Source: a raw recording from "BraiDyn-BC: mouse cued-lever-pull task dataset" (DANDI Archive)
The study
A collection linking wide-field calcium imaging of the dorsal cortex to behaviour while 25 mice learn, over 15 sessions, to pull a lever after a tone for water. The same mice were also imaged at rest and during sensory stimulation under anaesthesia.

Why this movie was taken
It is one of the awake resting-state recordings, made before the first training day; nobody chose it for what it shows. Head-fixed female mouse VG1-GC#125 (VGluT1-Cre::Ai162, 194 days old) expresses GCaMP6s in excitatory neurons, imaged through the intact skull: population activity, not single cells. No tones or rewards; the lever is free to pull. Olfactory bulbs at top, visual cortex at bottom, left hemisphere on the left. Left panel: blue-excited fluorescence, fixed contrast. Right panel: blue minus violet dF/F against each pixel's 25th percentile in this clip, -8.2% (black) to +30.6% (white); brighter means more active, and some blood-flow signal remains on vessels. 199 frames, 0-59.4 s, about 0.3 s apart, each averaging 9 raw frames, excerpted from a longer recording. Lever pulls logged around 9-14, 30-32, 35-39, 46-48 and 53-59 s; licks 46.0-46.3 s; load-sensor body movement is above average mainly around these times. Scale not recorded.

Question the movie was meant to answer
Where and when does cortical activity change at rest, and does it relate to spontaneous movement?

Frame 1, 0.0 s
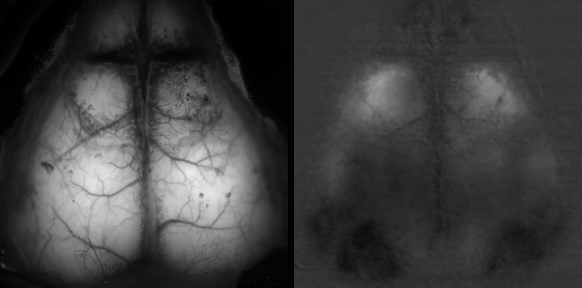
Excitatory neurons of the dorsal cortex are the subject here. They carry GCaMP6s, which brightens when spiking and synaptic input let calcium into cell bodies, dendrites and axons, so each cortical patch reports the summed activity of many cells, probably weighted toward the upper layers. Behind the olfactory bulbs lie frontal motor areas, then limb, trunk and whisker somatosensory cortex, retrosplenial cortex along the midline, and visual cortex at the back. Callosal axons and shared thalamic and neuromodulatory input usually keep the two hemispheres in step. With no tone or reward, the recording asks whether activity arises internally or follows the animal's own movements.

At the start, the cortex is unevenly active: frontal motor cortex is raised in both hemispheres, while parietal and retrosplenial cortex stay near or below their usual low level and the lateral visual areas are lowest. The matching left and right frontal patches suggest a shared bilateral drive. No lever pull is logged now, so this could be motor preparation, an unlogged face or tongue movement, or spontaneous frontal activity. GCaMP6s decays over roughly a second, so part of the signal may predate the clip. The posterior low may reflect quieter neurons, though imperfectly removed blood-volume change could contribute.

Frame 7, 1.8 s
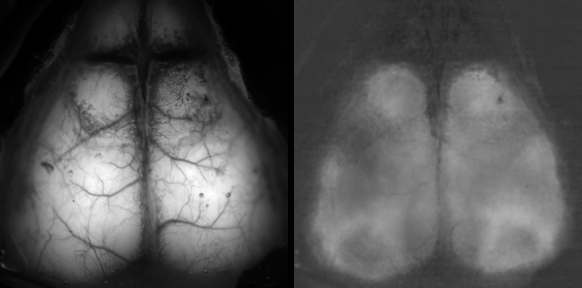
Excitatory neurons across nearly the whole dorsal cortex become active together at 1.8 s, after about 1.5 s of relative quiet. The frontal patches fade by 0.3 s, retrosplenial cortex along the midline is weakly raised until about 0.6 s, and lateral frontal and visual cortex then stay low. Within a single 0.3 s step, both hemispheres brighten, most strongly in frontal cortex, along the lateral margin and in areas around visual cortex, whose centre responds less. The left lateral frontal–somatosensory region also lags.

The olfactory bulbs barely change, which argues against a simple illumination shift. Such near-synchronous recruitment probably reflects shared drive, such as an arousal-linked neuromodulatory or thalamocortical burst. No lever pull is logged and the load sensor averages well below its session mean here, so a large body movement is unlikely, though a small whisker or face movement would escape it. The opening frontal patch also falls in the uncorrected fluorescence, so it probably was neural activity already ending, but with no pull following it there is little reason to read it as motor preparation.

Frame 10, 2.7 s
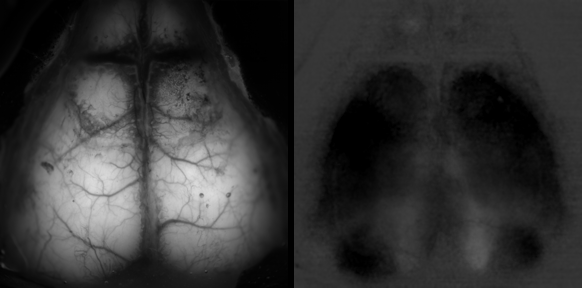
The cortex-wide burst is short and ends front first, visual cortex last: excitatory neurons around visual cortex peak at 2.1 s, more strongly on the right, just as the frontal response levels off. By 2.4 s signal has collapsed almost everywhere, first in lateral frontal–somatosensory cortex, and by 2.7 s those areas and central visual cortex are well below their usual low level. Only a strip between retrosplenial and visual cortex, probably medial higher visual or parietal areas, stays weakly raised, more on the right. The left lateral region never joins fully, so the earlier "lag" is better read as weak recruitment.

The drive has probably ended and been followed by a shared pause in firing. The uncorrected fluorescence falls just as far, so the trough is not created by the blood-flow correction. Halving in about 0.2–0.3 s is quick but within the spread reported for transgenic GCaMP6s neurons (half-decay 0.36 ± 0.30 s, PMC4177405). Dropping below the usual low level implies that these neurons normally keep up some background firing at rest and now fall quiet together. Vessel edges show relief at 2.1–2.4 s, but the brain shift is far too small to darken whole regions, and load-sensor movement is low.

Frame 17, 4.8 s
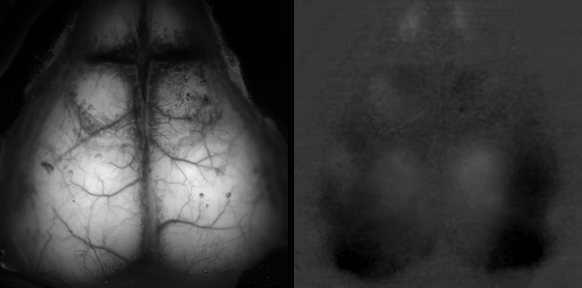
Excitatory neurons now activate in local, mirror-image groups rather than as one cortex-wide burst. The trough deepens laterally at 3.0 s, then lifts mostly within one step. Retrosplenial cortex brightens on both sides of the midline at 3.3 s, fades by 3.6 s and rises more weakly at 4.2 s, when most of the cortex is briefly near or above its usual low level. By 4.8 s the raised areas are faint paired patches farther lateral, probably hindlimb–trunk somatosensory or adjacent parietal cortex, about 3% on the right and 1% on the left, while visual and right lateral cortex dip again.

The olfactory bulbs, nearly silent in the earlier burst, rise from 3.6 s and peak around 4.2–4.5 s. Mitral and tufted cells there can express VGluT1, so this may reflect sniffing or an odour, separate from the cortical drive.

With no pull logged and little load on the movement sensor, the retrosplenial event looks internally generated, though a small postural shift could explain the somatosensory patches. The lateral swings are equally present in the uncorrected fluorescence, so they probably reflect changing calcium: a shared pause releasing region by region.

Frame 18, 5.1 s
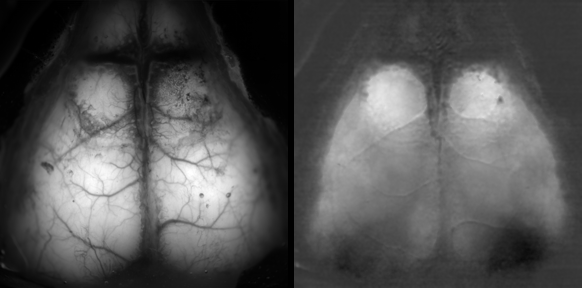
Excitatory neurons fire together across most of the dorsal cortex again, about 3.3 s after the first burst but with a different layout. Within one 0.3 s step, both frontal motor areas rise most, to over 20%, the lateral margins follow, and central visual cortex stays low, especially on the right; the first burst recruited frontal cortex less and the surround of visual cortex much more. The paired somatosensory–parietal patches from 4.8 s are absorbed into the general rise and no longer stand out, so they did not seed a visible spreading wave. The small olfactory-bulb patches dim as the cortex ignites, a hint that the bulbs follow their own drive.

A bilateral event that recurs with a changing centre suggests a shared input, probably an arousal fluctuation or a small face or whisker movement, that meets different local excitability each time. No pull is logged until about 9 s and load-sensor movement is well below average. The frontal patches end abruptly along veins and clear-bone borders, so those edges are probably optical rather than functional. The rise itself is nearly as large in the uncorrected fluorescence, so it is a real calcium event.

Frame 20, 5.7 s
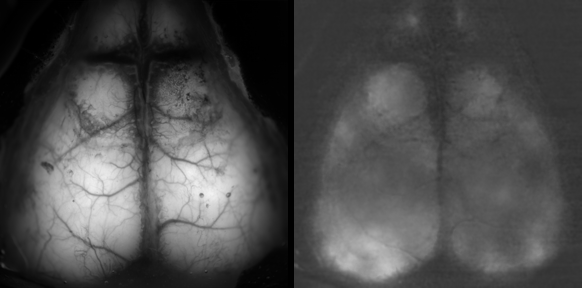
The second burst peaks and collapses within about 0.6 s, and visual cortex again follows the front. Excitatory neurons in frontal motor cortex and along the lateral margins peak at 5.4 s, while left visual cortex is still climbing out of its dip and right visual cortex remains low. By 5.7 s frontal and central cortex have dropped steeply, yet posterior and lateral visual areas are at their highest of this burst so far, far more strongly on the left.

This repeated order could reflect visual neurons being released late from a shared pause, or a separate, slower input reaching them. The left–right difference argues against a purely uniform arousal signal. The frontal fall, about two-thirds in one step, is as steep in the uncorrected fluorescence, so it is better explained by firing that stops abruptly than by blood flow or brain motion. Brief, large, bilateral frontal–lateral events are also known as an epileptiform side effect in some GCaMP6 transgenic lines, where they usually spare visual cortex (PMC5604087); fluorescence alone cannot exclude that here, though this mouse's genotype was not among those tested. Small paired olfactory-bulb patches return already at the cortical peak, so bulb and cortex need not alternate.

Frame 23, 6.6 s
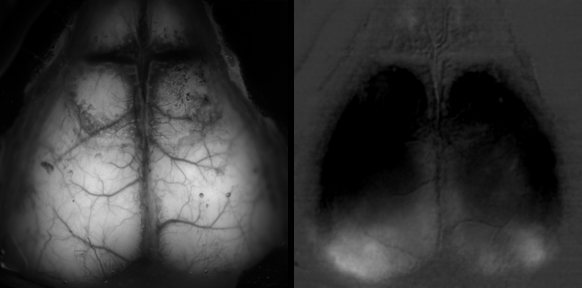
Visual cortex now separates from the rest of the dorsal cortex: its excitatory neurons stay active while frontal and lateral somatosensory areas fall far below their usual low level. Left visual cortex peaks around 6.0 s. Right visual cortex joins within that same step, mostly along its lateral side, and both sides fade slowly to 6.6 s, a pace that fits GCaMP6s decay. This late right-sided response weakens my earlier argument from left–right difference: the response is bilateral but unequal. Its persistence favours a separate visual drive, perhaps visual input or arousal-related gain, over a delayed tail of the burst.

Frontal motor and lateral frontal–somatosensory cortex darken together by 6.0 s, then the trough deepens and spreads into the whisker region on both sides by 6.3 s, largely sparing retrosplenial cortex. The uncorrected fluorescence reaches about 10–12% below its usual low level, deeper than the corrected signal, so a shared pause in background firing is the best reading. Vessel relief returns at 6.0 s with a slight brain shift, too small to darken whole regions; no pull is recorded and load-sensor movement is about half its average. The bulbar patches fade.

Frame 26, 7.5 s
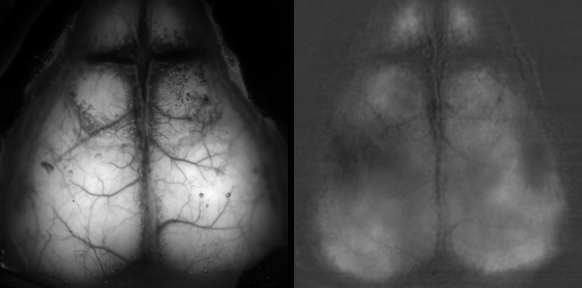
Excitatory neurons return to moderate, patchy activity across both hemispheres rather than firing another burst. At 6.9 s, medial frontal and retrosplenial cortex are raised on both sides, with lateral patches that are stronger on the right, probably in whisker somatosensory cortex. By 7.5 s the frontal patches broaden into motor cortex and right visual cortex catches up with left. A right focus, probably posterior somatosensory or parietal cortex, now stands out, while cortex lateral to it dips. Left lateral somatosensory cortex stays low, as in earlier events.

The trough vanishes in one 0.3 s step. Blood volume usually changes more slowly, whereas neurons that resume firing together after a pause would lift GCaMP6s this fast.

Both olfactory bulbs brighten from 7.2 s, about 3 s after their 4.2–4.5 s peak, suggesting renewed sniffing. This time they rise with the cortex, so the two drives need not alternate. Frontal activity could precede the pull near 9 s, but similar frontal rises occurred without one.

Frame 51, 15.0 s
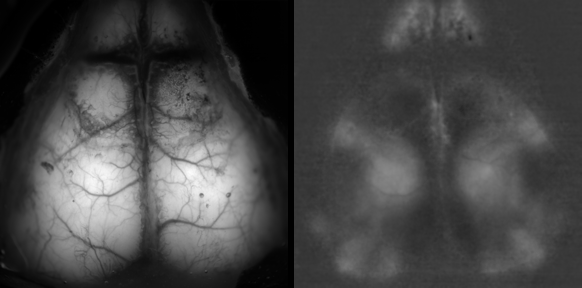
Excitatory neurons now hold a sustained, mirror-image pattern around the logged pulls, unlike the brief earlier bursts. The right posterior focus seen at 7.5 s grows first, by 7.8 s, and the left joins by 8.4 s, so paired patches in probable limb–trunk somatosensory cortex and lateral visual areas are strongly active before the first pull near 9 s. Visual areas fall by about half between 9.9 and 11.7 s. The somatosensory pair holds at roughly 20% or more through 12.0 s, then halves by 13.8 s although the lever is still being pulled, and is still weakly raised at 15.0 s.

Several seconds of activity outlast GCaMP6s decay, so firing probably continues, driven by limb and postural feedback. Load-sensor movement is high from about 8 to 14 s, so whole-body movement, not one paw alone, fits the bilateral layout, and it may begin before the logged pull. Frontal motor cortex stays near its usual low level, so the 7.5 s frontal rise was not sustained preparation.

The bulbs stay active until about 14 s and weaken by 15.0 s, consistent with movement-linked sniffing. Paired anterolateral patches, possibly orofacial somatosensory, stand out again from 13.8 s. The midline signal follows the sinus and is probably vascular.

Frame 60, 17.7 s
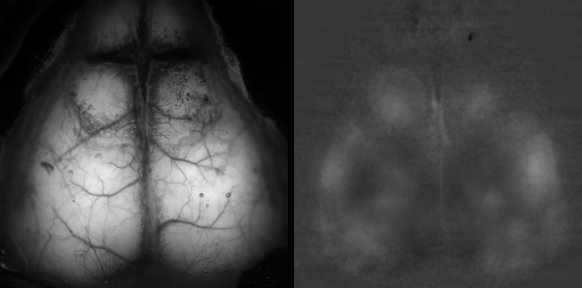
The movement-linked pattern shuts down and a different network appears. Excitatory neurons in the probable limb–trunk somatosensory pair finish quieting after pulling stops: the right side falls largely by 15.6 s, while the left fades until about 16.8 s, slower than GCaMP6s decay alone, so some firing probably lingers there. The anterolateral patches decline with it, and the bulbs fall below their usual low level by 16.8 s before partly recovering, consistent with a lull in sniffing. Posterior visual cortex outlasts both, especially on the right.

From 16.8 s, frontal motor cortex rises on both sides. Lateral somatosensory cortex, probably whisker-related, joins at 17.1 s, first more strongly on the left, then by 17.4 s on the right. No pull is logged and load-sensor movement is low, so whisking could explain this frontal–lateral pairing, though an internal resting-state fluctuation is also possible. The switch of sides suggests that each hemisphere's whisker cortex can be recruited separately.

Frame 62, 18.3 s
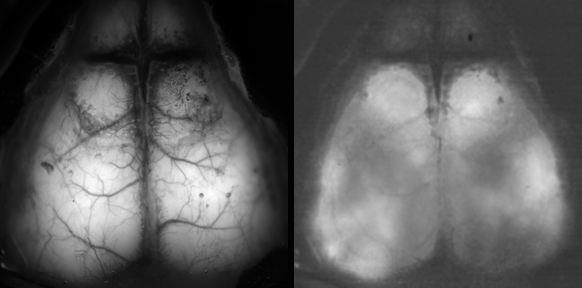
Excitatory neurons across the dorsal cortex ignite together in a third broad burst, about 13 s after the second. Frontal motor and lateral somatosensory cortex, already weakly active at 17.7 s, jump in one step at 18.0 s and rise further or hold by 18.3 s. That earlier pairing therefore looks less like a separate network taking over than like the lead-in to this burst. Its strongest lateral response remains on the right, probably in whisker cortex.

Left posterior and visual cortex rises strongly by 18.3 s while right visual cortex lags, much as it did around 5.7 s. Central somatosensory cortex between the leading areas stays lower, so this looks less like a continuous front-to-back wave than like staggered recruitment by shared input, probably arousal-linked or from unlogged whisking. No pull is logged and load-sensor movement is low. The bulbs rise only faintly. The frontal patches are sharply cut off by veins and bone borders, an optical edge, but their rise is nearly as large in the uncorrected fluorescence and the brain is almost still, so the activity is real.

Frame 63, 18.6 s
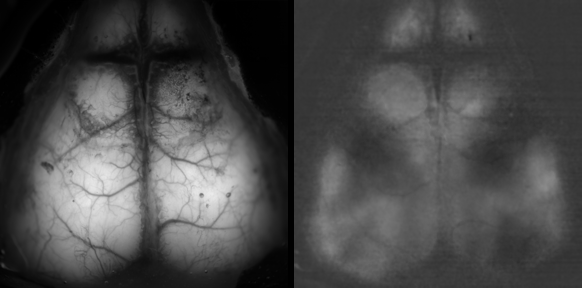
The third burst collapses within one 0.3 s step, leaving excitatory neurons weakly active in two places: paired lateral strips, probably whisker somatosensory cortex and its neighbours, and the two frontal motor patches, each still at about 6–9%. Frontal cortex has fallen furthest to get there, and the central and lateral frontal–somatosensory areas that joined least are back near their usual low level. The lateral strips were already rising before the burst and remain slightly stronger on the right, which fits continuing whisker input or GCaMP6s decay.

Left visual cortex fades with the front instead of peaking after it, and right visual cortex stays low, so my 18.3 s "lag" there looks more like weak recruitment so far.

Both olfactory bulbs brighten sharply as the cortex falls, more strongly than at 5.7 s. Sniffing linked to whisking could explain this, but no movement is logged. The frontal drop is also seen in the uncorrected fluorescence with almost no brain shift, so it points to firing that stops abruptly.

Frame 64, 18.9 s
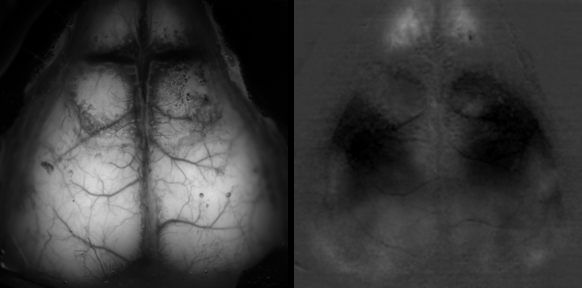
Excitatory neurons across the dorsal cortex complete the burst's shutdown, and a mirror-image trough replaces it. Lateral frontal–somatosensory cortex, already the lowest region at 18.6 s, drops to the display floor on both sides. Left frontal motor cortex returns to about its usual low level while the right falls below it. Medial and retrosplenial cortex are spared, and visual cortex stays near or slightly above its low level, with small posterolateral patches on both sides. The third burst therefore ends like the second, without its strong late visual response.

The whisker-area strips largely vanish within this one step, so my 18.6 s suggestion of continuing whisker input now looks weak; they were probably the tail of the burst. A shared pause in background firing is the likeliest cause of the trough: it is deeper still in the uncorrected fluorescence, and the brain shift is too small to produce it. A burst followed by a pause, repeated, suggests a common cortical or thalamocortical mechanism, such as a surge of inhibition after synchronous firing.

The olfactory bulbs brighten further, more on the left, supporting a separate drive, probably sniffing.

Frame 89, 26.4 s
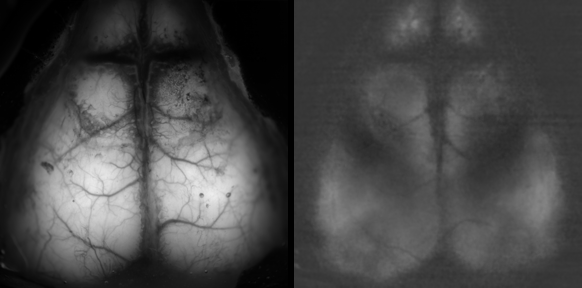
Excitatory neurons settle into a quieter, midline-centred state, then hand activity to sensory cortex. The trough is deepest at 19.2–19.5 s and briefly includes visual cortex; by 20.1 s it has contracted to central and lateral somatosensory patches, deepest on the right, while retrosplenial cortex is raised on both sides. Retrosplenial activity then pulses, with peaks near 21.0, 22.4 and 24.0 s and returns to its usual low level between them, roughly every 1.5 s. Visual cortex is mostly low, apart from a rise near 22.2 s. In awake rats, retrosplenial cortex belongs to a default-mode-like network (PMC3220684), so this may be internally driven quiet rest. The bulbs are also quiet, which fits shallow breathing.

After a lateral dip at 24.9 s, paired anterolateral, limb–trunk and visual patches appear at 25.2–25.5 s. By 26.4 s lateral somatosensory strips, probably whisker or auditory cortex, dominate and the bulbs brighten again. Renewed whisking and sniffing, or rising arousal, could explain this, but no pull is logged and load-sensor movement is very low. The limb–trunk pair therefore does not require lever pulling or large body movement, though here it is brief and about half as strong as during pulls, which weakens my 15.0 s feedback reading a little.

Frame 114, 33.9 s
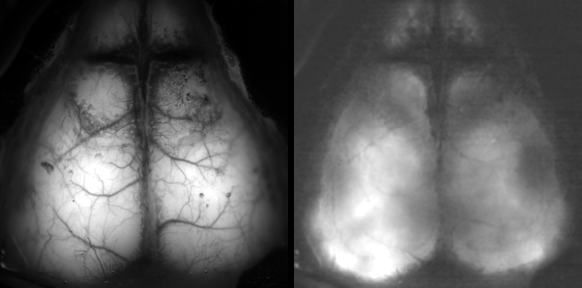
Excitatory neurons pass from quiet into movement-linked activity that starts with a cortex-wide burst and shifts from frontal to posterior cortex. The lateral strips fade and a paired central somatosensory trough remains through 28.8 s. At 30.0 s, as pulling begins, frontal motor cortex and the anterolateral margins are active on both sides; at 30.3 s nearly the whole dorsal cortex joins within one step. From 30.6 s frontal activity recedes, and by 31.5 s limb–trunk somatosensory and visual cortex dominate, much more strongly in right somatosensory cortex. This order could reflect motor drive followed by limb feedback and arousal-related visual gain, but frontal–lateral activity also appeared without a pull.

Most activity falls by 32.7 s, leaving a left limb–trunk focus and posterior visual strips, then returns broadly by 33.9 s, now stronger on the left. With the next pulls logged from about 35 s, this repeats the pre-pull activation of 8.7 s and may mark unlogged body movement; the recurring link restores some support for the feedback reading I weakened at 26.4 s. The bulbs, dark at 28.8–30.0 s, brighten from 30.6 s, consistent with renewed sniffing. The sinus flips from bright to dark, so vascular or motion signal contributes near the midline.

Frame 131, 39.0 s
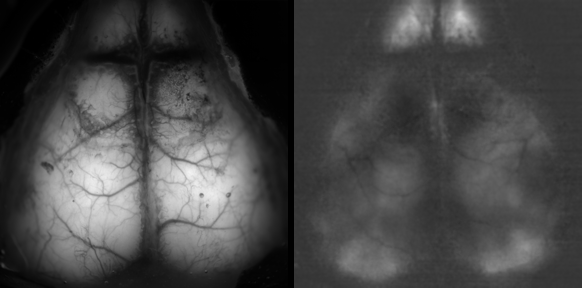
Excitatory neurons settle back into the sustained, mirror-image pattern of the first pulling bout. Left limb–trunk and visual cortex peak at 34.2 s, before the pulls logged from about 35 s. As frontal motor cortex falls by 34.8 s, the limb–trunk somatosensory pair stands out and stays high through 37.2 s, with a compact left focus. Its return around logged pulls strengthens the limb and postural feedback reading, though general arousal could contribute. Visual activity declines more gradually, and retrosplenial cortex stays comparatively low, opposite to the quiet period near 21 s and consistent with that area favouring rest.

From 37.8 to 38.4 s a broad frontal–lateral burst is superimposed, strongest in right lateral frontal–somatosensory cortex but sparing retrosplenial and medial visual areas. It builds and fades over about a second, more slowly than the earlier bursts, and is gone by 39.0 s, when the limb–trunk pair is also weak as pulling ends, leaving posterior visual patches. Bursts therefore occur with or without pulls; this one is as large in the uncorrected fluorescence, so it is neural rather than a product of brain motion.

The olfactory bulbs brighten by 35.7 s and remain high through the burst and its collapse, supporting separate drive, probably sustained sniffing. The bright sinus is probably vascular.

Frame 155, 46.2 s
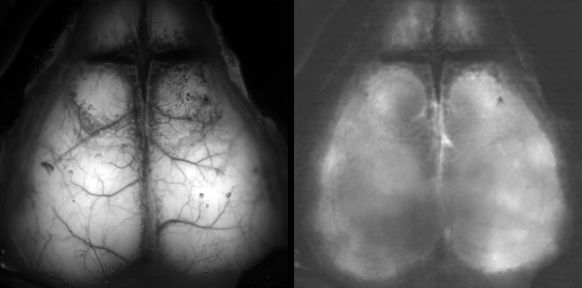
Excitatory neurons pass through about six quiet seconds of shifting networks, then ignite across the dorsal cortex as licking and pulling begin. As the limb–trunk pair fades the whole cortex dips around 39.6 s, then frontal motor cortex leads at 40.2 s above paired lateral troughs. Both visual cortices and both lateral foci are active by 40.8 s; by 41.4 s left visual cortex and a right lateral focus, probably whisker or auditory, dominate, while right visual cortex has already dropped. Then nearly everything dims. Visual cortex can thus be sustained on one side alone. At 43.8 s retrosplenial cortex joins frontal and lateral strips with no pull logged, supporting its link to rest, though not as an isolated network; by 45.0 s mainly the lateral pair persists. The bulbs stay weak throughout, consistent with little sniffing.

Activity spreads across most of the cortex by 45.6 s, about 0.4 s before the first logged lick contact at 46.0 s and 0.8 s before the pull, and peaks near 46.2 s, strongest on the right, including limb–trunk, anterolateral and right visual cortex, while left medial visual cortex lags; the bulbs return. Tongue and forelimb drive plus arousal probably combine. The cortex precedes lick contact, but the tongue, jaw or body may have started moving before the sensor was touched.

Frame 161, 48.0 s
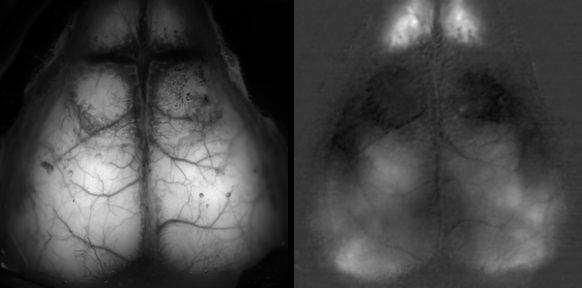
Excitatory neurons narrow from the cortex-wide burst to the limb–trunk and posterior networks seen in earlier pulling bouts. Frontal motor and lateral cortex peak at 46.5 s, as licking ends. The limb–trunk somatosensory areas, compact on the left and broader on the right, then stand out through 47.7 s while pulling continues, and dim by 48.0 s. This order fits brief orofacial and motor drive or arousal, followed by longer limb and postural feedback. Posterolateral visual areas outlast both, but left medial visual cortex never joins strongly, so its 46.2 s "lag" was weak recruitment.

Frontal decline to baseline takes about a second, slower than the earlier collapses, as if firing tapers here rather than stopping at once. The final frontal–lateral trough is shallower than those after the resting bursts and fits a milder pause.

Both olfactory bulbs brighten strongly from 46.8 s and stay high, again consistent with separately driven sniffing.

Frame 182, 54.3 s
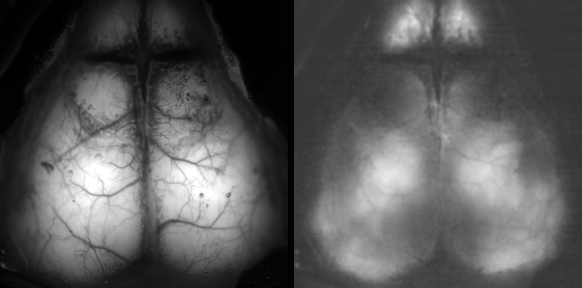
Excitatory neurons pass through a quiet interlude and then rebuild the posterior pattern as the last pulling bout begins. By 49.2 s the limb–trunk and visual areas have faded and both olfactory bulbs are below their usual low level. Paired anterolateral strips, probably orofacial and lateral frontal cortex, then stand out alone at 50.1 s and persist more weakly to about 51.6 s. With no lick or pull logged and the bulbs quiet, this could be facial movement without strong sniffing, or an internally driven resting network.

At 51.9 s frontal and lateral cortex rise again together with the bulbs while the left limb–trunk area stays low, and by 52.2 s moderate activity spans most of the cortex, perhaps rising arousal. The limb–trunk pair then builds in both hemispheres, right first, reaching 13–16% by 52.8 s, about half a second before the pull logged near 53.3 s, and strengthens to 54.3 s, while frontal motor cortex stays low. As at 8.7 s, the pair thus leads the logged pull. Body movement that starts before the lever moves could supply the feedback, but a preparatory or arousal signal would look the same.

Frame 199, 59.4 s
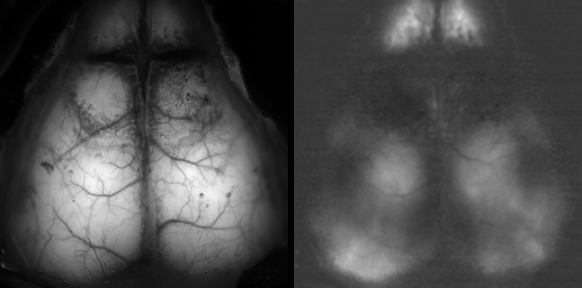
Excitatory neurons hold the limb–trunk somatosensory pair active for most of the last pulling bout, then begin to let it fade. The pair stays high through 58.5 s, too long for GCaMP6s decay alone, so firing is probably renewed by limb and postural feedback. Both sides rebrighten at about 56.7 s, with the next logged pull, suggesting fluctuating movement-related input rather than one fixed drive. By 59.4 s both sides are at about half their earlier level, around the logged end of pulling. Left posterior visual cortex is now more active than right, perhaps again outlasting the somatosensory response.

Frontal motor cortex stays near its usual low level from 55.2 s, and retrosplenial cortex is only weakly raised, so pulling does not require sustained frontal activation here. The bulbs stay bright, consistent with continued sniffing. Load-sensor movement is high through the whole bout. Overall, the sustained pattern recurs with movement, but correlation cannot separate feedback from arousal.

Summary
Excitatory neurons of the dorsal cortex alternated between two modes, mostly in mirror image across the hemispheres. In the first, brief bursts recruited frontal motor cortex, the lateral margins and often visual cortex within one or two 0.3 s steps (1.8–2.1, 5.1–5.7 and 18.0–18.3 s), with a layout that varied: the first centred on the surround of visual cortex, the next two on frontal and lateral cortex. Broad activations also occurred as pulling began at 30.3 s, at 38.1 s and, with licking and pulling, at 46.2 s. The resting bursts ended in deep troughs that are at least as deep in the uncorrected fluorescence, with far too little brain shift to explain them, so they probably reflect a shared pause in firing.

In the second, the probable limb–trunk somatosensory pair and posterior visual areas stayed active for seconds around pulling (8.1 to about 15, 30.6–38.7 with a dip at 32.7–33.0, 45.6–47.7 and 52.8–59.4 s), while frontal cortex was often low. Between bouts, quieter networks appeared, including retrosplenial pulses about 1.5 s apart at 21–24 s. The olfactory bulbs brightened around pulling, but also followed their own course. Shared arousal probably drives the bursts, and renewed limb and postural input the sustained pattern.

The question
Partly answered. Resting activity changes throughout the clip, both as brief, broad bursts and in regional networks. Limb–trunk cortex and the bulbs are most clearly tied to movement: averaged over 2 s, both follow load-sensor body movement closely (r about 0.93), frontal motor cortex hardly at all. The relation is not exclusive, because the pair also appeared weakly at 25.2–25.5 s without movement, and it was already raised before pulls logged near 9, 35, 46 and 53 s. The bursts at 1.8, 5.1 and 18.0 s came with no pull and low load-sensor movement; others came with pulls (30.3, 38.1, 46.2 s). The movie cannot separate movement command, sensory feedback and arousal, exclude unlogged face or whisker movement, or fully remove vascular signal along the sinus.

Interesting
1. The three movement-free bursts, each followed by a trough, may be arousal events, but brief, large, bilateral frontal–lateral events are also a known epileptiform side effect in some GCaMP6 lines (PMC5604087). This genotype was not tested there, and the spread into visual cortex and changing layout are less typical. Confidence is high that they are real calcium events, low for the cause. Record local field potential and pupil together.

2. The olfactory bulbs follow a partly separate drive: they brightened as the third burst collapsed (18.6–18.9 s) and at 26.4–27.3 s without body movement, and stayed bright late in pulling (59.4 s). Sniffing could explain this. I am fairly confident of the dissociation, but not of its cause. Record nasal airflow under controlled odours.

3. Visual cortex is recruited unequally, with the left stronger at 5.7, 18.3, 33.9 and 59.4 s and the right at 2.1, 8.1 and 46.2 s. A side that switches argues against uneven bone or illumination and for unequal visual input or local gain. Confidence is moderate for the pattern, low for the cause. Compare darkness with light, track both eyes and map retinotopy.

4. Limb–trunk activity outlasts any single calcium transient and stays bilateral, while frontal cortex stays near its low level (55.2–59.4 s). Whole-body posture may matter more than the pulling paw. Confidence is moderate. Track all limbs on video and compare passive limb movement.

